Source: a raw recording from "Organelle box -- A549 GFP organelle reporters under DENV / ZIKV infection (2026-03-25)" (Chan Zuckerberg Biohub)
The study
Live A549 human lung adenocarcinoma cells, each well carrying one GFP-tagged organelle marker (NPM1, H2BC21, ACTB, SLC3A2 or G3BP1), were imaged in 3D on a spinning-disk confocal with Dengue virus, with Zika virus, or uninfected (two replicate wells).

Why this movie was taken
It is one of nine fields from the Zika well (D2) with the chromatin marker, part of a systematic collection across markers and conditions; nobody chose it for what it shows. Left: GFP-H2BC21, the archive's maximum projection, which may not span the cells' whole depth; gamma 0.7, and the brightest parts can saturate. Right: label-free phase, one plane. Four frames, at 0, 6, 12 and 18 h after the first; filming began a few hours after virus was added, exact delay and dose not given. Scale 0.353 µm per pixel. No channel reports which cells are infected. Cells can move, divide or detach unseen between frames. No correction for bleaching, drift or focus was added. Companion Zika, Dengue and uninfected movies share the layout and fixed contrast; fields of one well may overlap and are not independent replicates.

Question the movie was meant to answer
In a well given Zika virus, do the number, shape and chromatin appearance of nuclei, and the look of the cells in phase, change over 18 h, and if so how?

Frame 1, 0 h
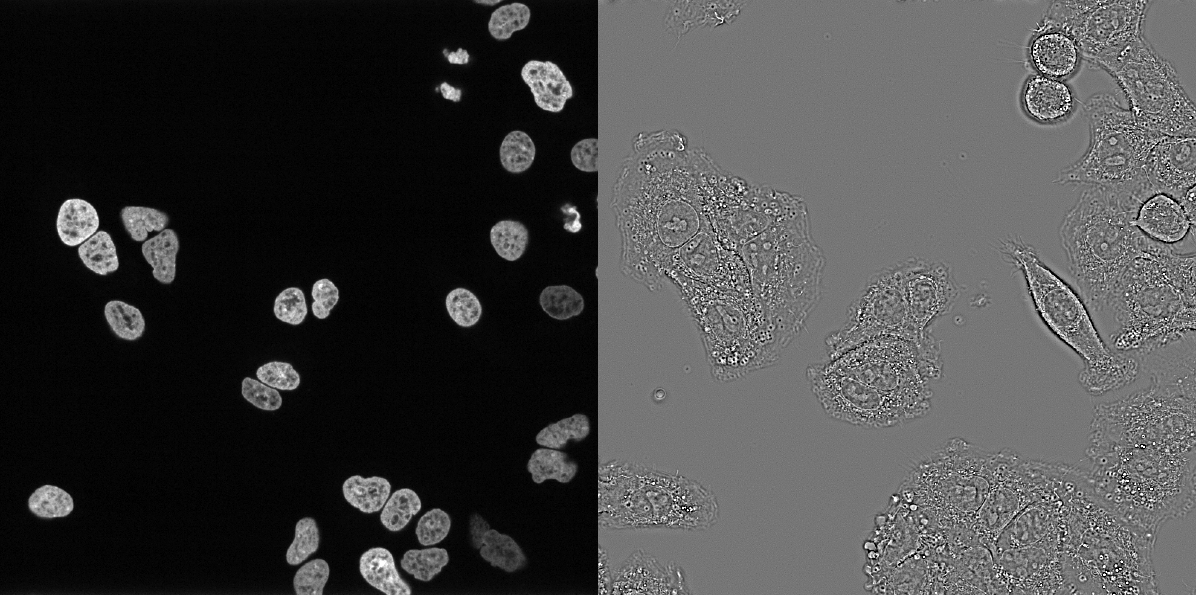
These A549 lung adenocarcinoma cells carry GFP on the histone H2BC21, which is built into nucleosomes, so the signal maps DNA packing: diffuse in interphase, compact in mitosis or dying nuclei. Zika virus is an RNA virus known from other work to replicate on remodelled ER membranes in the cytoplasm, so nuclear changes would be largely indirect, through stress, interferon signalling, cell-cycle disturbance or death. The experiment asks whether such effects appear over 18 h; which cells are infected is unknown.

At this point, a few hours after virus addition, most cells look healthy and attached. They lie in flat islands with thin spread margins, separated by open substrate. Most nuclei are in interphase, with finely textured chromatin around dark, H2B-poor holes, the larger of which are probably nucleoli. Several nuclei are indented or lobed, which is common in this cancer line and not in itself a sign of infection.

The population is probably cycling: two touching round cells each hold a small, dense chromatin mass, most likely sisters finishing division. A third rounded cell has very bright, irregular chromatin, which could be mitotic or apoptotic. One island has a blebbed edge, and one cell is spindle-shaped; with no earlier frame, neither can be attributed to virus.

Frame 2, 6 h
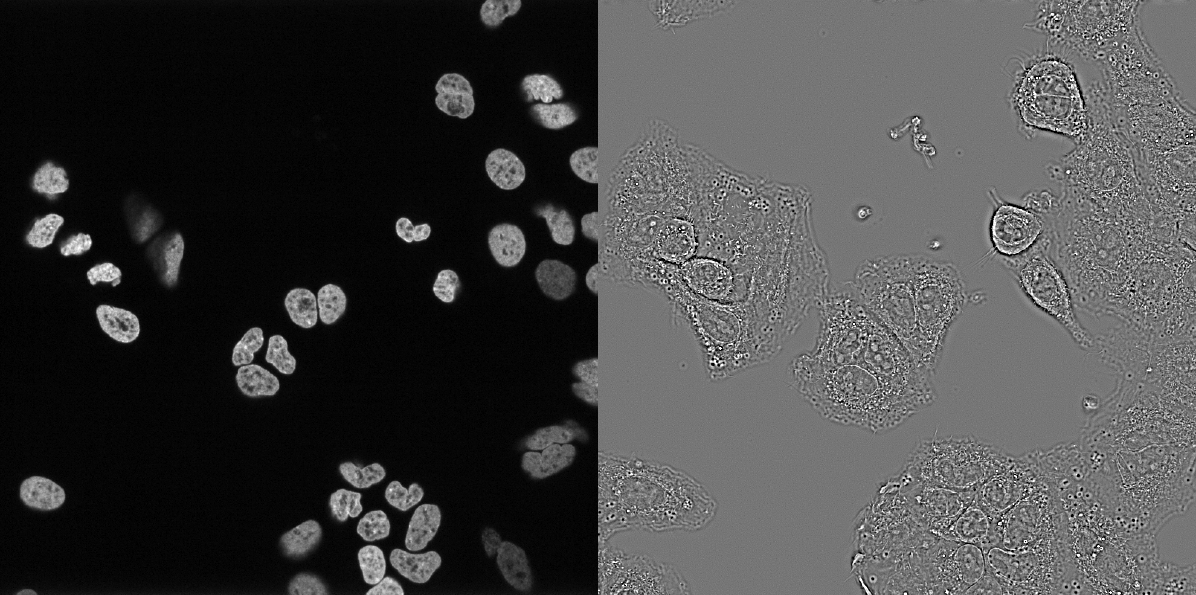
The population is dividing faster than it is losing cells: nuclei in view rise from about 30 to just over 40, though some may have moved in at the edges. In the left island, five nuclei become seven, most simply because the two brighter neighbours each divided. One resulting pair is still small, dense and ragged, in two cells rounded up on the sheet, so these are probably sisters rebuilding nuclei and not yet respread. The lower island also gains a few nuclei and the middle island one, a close pair replaces the large bright nucleus at the upper right, and the spindle cell is replaced by two cells with small nuclei, probably its daughters.

The earlier round sisters now hold expanded, textured nuclei side by side, as expected after mitotic exit. The third rounded cell, left open before, was probably mitotic too: an ordinary nucleus lies near its place, without fragments. A second, cut by the edge of view, may be its sister or a neighbour that was already there.

The blebbed margin has smoothed, so that blebbing was transient. Any infection here has not visibly stopped cycling or caused widespread death. Two left-island nuclei look dim and blurred, probably lying partly outside the imaged depth rather than losing chromatin.

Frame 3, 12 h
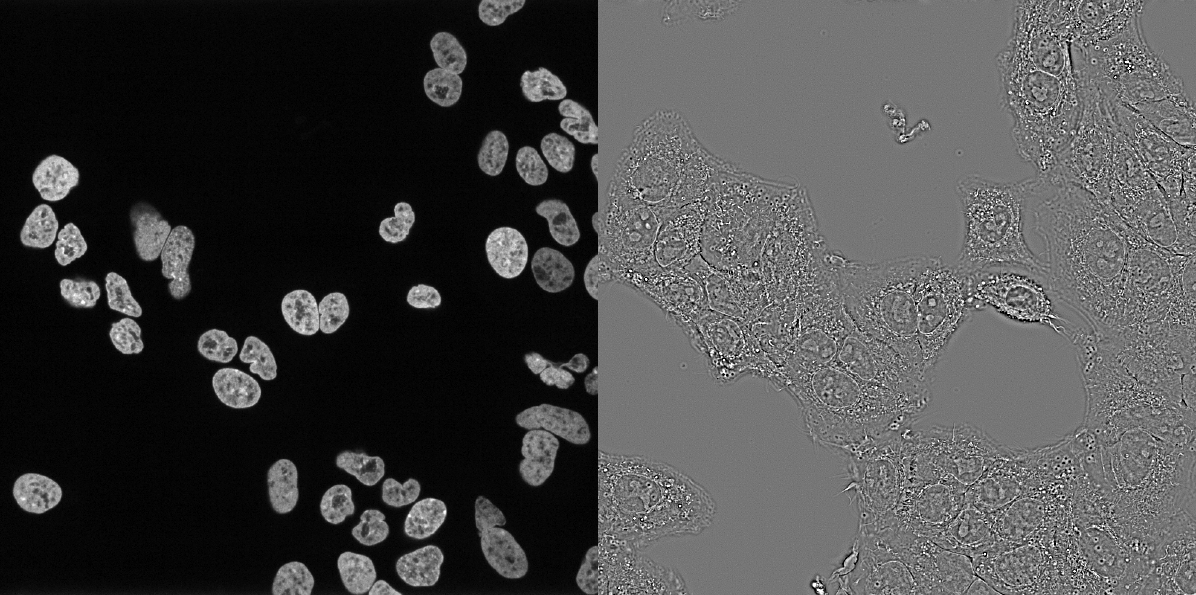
The islands are knitting into a connected sheet as cells multiply and spread. The left, middle and lower islands now touch and, with the right-hand sheet, enclose a cell-free gap. Nuclei in view rise from just over 40 to the mid-to-high 40s, though some may have entered at the edges. In the left island, two small nuclei near the place of one larger one probably mark a division.

The ragged pair there now has larger, smoother nuclei, supporting recent mitotic exit. Of the spindle cell's probable daughters, one has flattened and keeps its bilobed nucleus, while the other stays thick and stretched between neighbours. The dim left-island nuclei are sharper and brighter, supporting the depth explanation.

One lobed nucleus near the right edge, beside smaller bodies, could be misshapen, fragmenting or overlapping. Elsewhere chromatin looks like interphase, without obvious mitotic figures; mitosis is brief enough to be missed at this sampling. Zika can cause large cytoplasmic vacuoles in other human cells, but none are evident, so infection remains undetermined.

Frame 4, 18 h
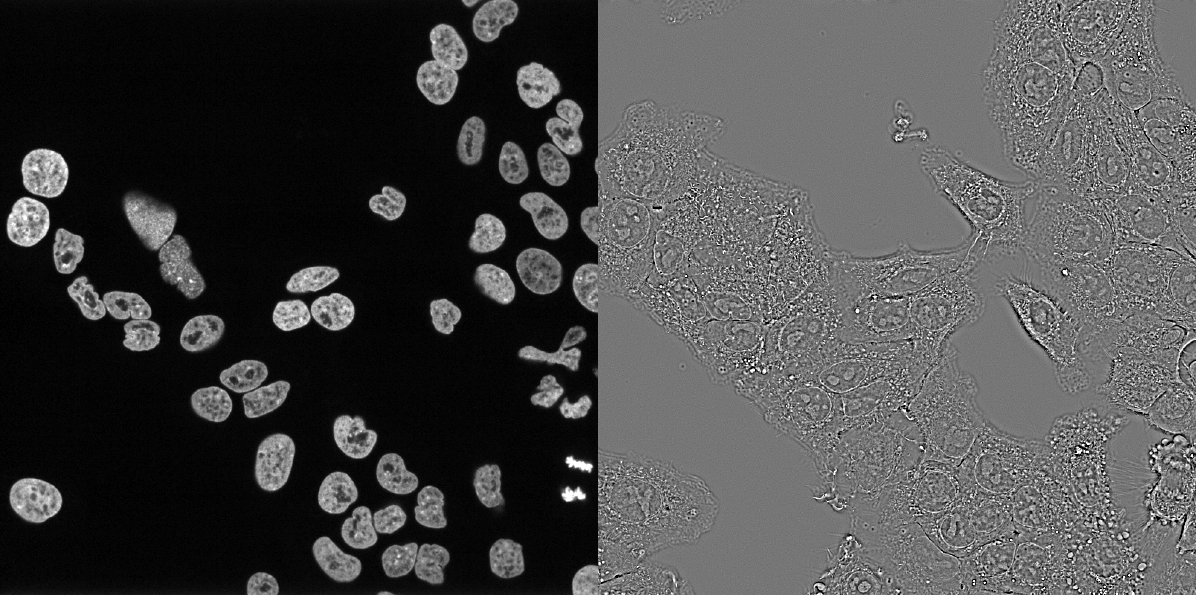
The cells are still dividing at 18 h, most visibly near the right edge. There one rounded cell, anchored by fine retraction fibres, holds two parallel, highly compact chromatin plates about 11 µm apart, centre to centre. This is most likely late anaphase: paired plates fit segregating chromosomes better than apoptotic fragments. Two large neighbouring nuclei seen here at 12 h are gone. Besides the plates, two small, ragged nuclei now lie close by, so probably both cells entered division.

The mitotic cell is studded with blebs, and bleb-like beads also line the cells across the bare patch that its rounding probably helped open. Blebs form at the poles of normal anaphase cells (PMC8065111). The bordering cells may bleb because they retracted or recently divided; their nuclei are intact, but local stress cannot be excluded.

Nuclei in view rise to the low-to-mid 50s. Two smaller nuclei replace one large, bright nucleus in the right sheet, probably its daughters. The strangely lobed nucleus keeps its thin connections, interphase texture and total area after 6 h, favouring stable deformation over apoptotic fragmentation.

The thick bridging cell has come away from the middle island and stretched into the gap, so contacts remain dynamic. One oval ringed structure in the upper-right sheet could be a vacuole or a small intercellular gap. Over 18 h, no widespread death or shared chromatin change appears; infection is neither shown nor excluded.

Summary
These A549 cells carry GFP on histone H2B, so the signal follows chromatin as it packs for mitosis and opens again in interphase. Through the 18 h the population grew and spread. Nuclei in view rose from about 30 at 0 h to just over 40 at 6 h, the mid-to-high 40s at 12 h and the low-to-mid 50s at 18 h, though some may have entered at the edges.

At 0 h two round cells held compact chromatin, and by 6 h expanded nuclei lay near their place. Ragged, probably newly separated nuclei in the left island at 6 h were larger and smoother by 12 h. At 18 h a rounded cell held paired compact plates about 11 µm apart, most likely late anaphase, beside another small, ragged pair, so the cells were still dividing. Meanwhile the islands met by 12 h and enclosed a cell-free gap; contacts stayed dynamic, since a bridging cell had detached from the middle island by 18 h.

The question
The movie answers this partly. Number clearly changed: nuclei rose about 1.7-fold across the four frames, close to the roughly one-day doubling known for A549 (27 h in PMC2657126), but edge traffic and loss were not measured. Shape varied from cell to cell, with indented nuclei present from 0 h and a strikingly lobed one at 12 and 18 h; no population-wide shift is evident. Chromatin changes fit the cell cycle (0, 6 and 18 h). In phase, islands spread and joined, without widespread death or obvious Zika-type vacuolation. Blebbing was local: one margin at 0 h, gone by 6 h, and the dividing cell and its neighbours at 18 h.

Uninfected fields from both wells look much the same. Counted automatically, nuclei rose 1.6- to 1.9-fold over 18 h in three uninfected fields, against 1.7-fold here and 1.4-fold in another, denser Zika field. Nuclear area, share of indented nuclei and H2B texture here stayed within the uninfected range, and blebbed cells occur there too. So no Zika effect is detected, but this cannot exclude one: infection is unmarked, there is one Zika well, and fields may overlap. The time is also early: in A549 cells given Zika at one infectious unit per cell, rounding lowered impedance only from about 24 h after infection (PMC9431523).

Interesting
1. Near the right edge, one nucleus keeps thin connections between its lobes at 12 and 18 h, with its total area unchanged. It could reflect a segregation error, a weak lamina or squeezing. I am fairly confident of the shape, if these are one nucleus and not overlapping ones, but unsure of the cause. Strongly lobed nuclei, some with small attached bodies, also occur in uninfected wells, so virus is not needed. Lamin and centromere staining with frequent 3D imaging would test it.

2. Several nuclei are bean- or horseshoe-shaped. In astrocytoma cells, a Zika compartment beside the nucleus typically bends it into a bean; mature compartments were seen in 23% of infected cells at 12 h and 79% at 24 h (PMC8699624). Here some nuclei were indented at 0 h and indentation did not rise above the uninfected range, so a viral role is speculative. Staining for viral NS3 or dsRNA, with blinded shape scoring against uninfected wells, would test whether indentations sit beside viral compartments.

3. The spindle cell's probable daughters behave differently: one flattens by 12 h, while the other bridges islands and then detaches. They could differ in adhesion or contractility. Their kinship is inferred across 6 h, so confidence is low; imaging every few minutes with a focal-adhesion marker would test it.

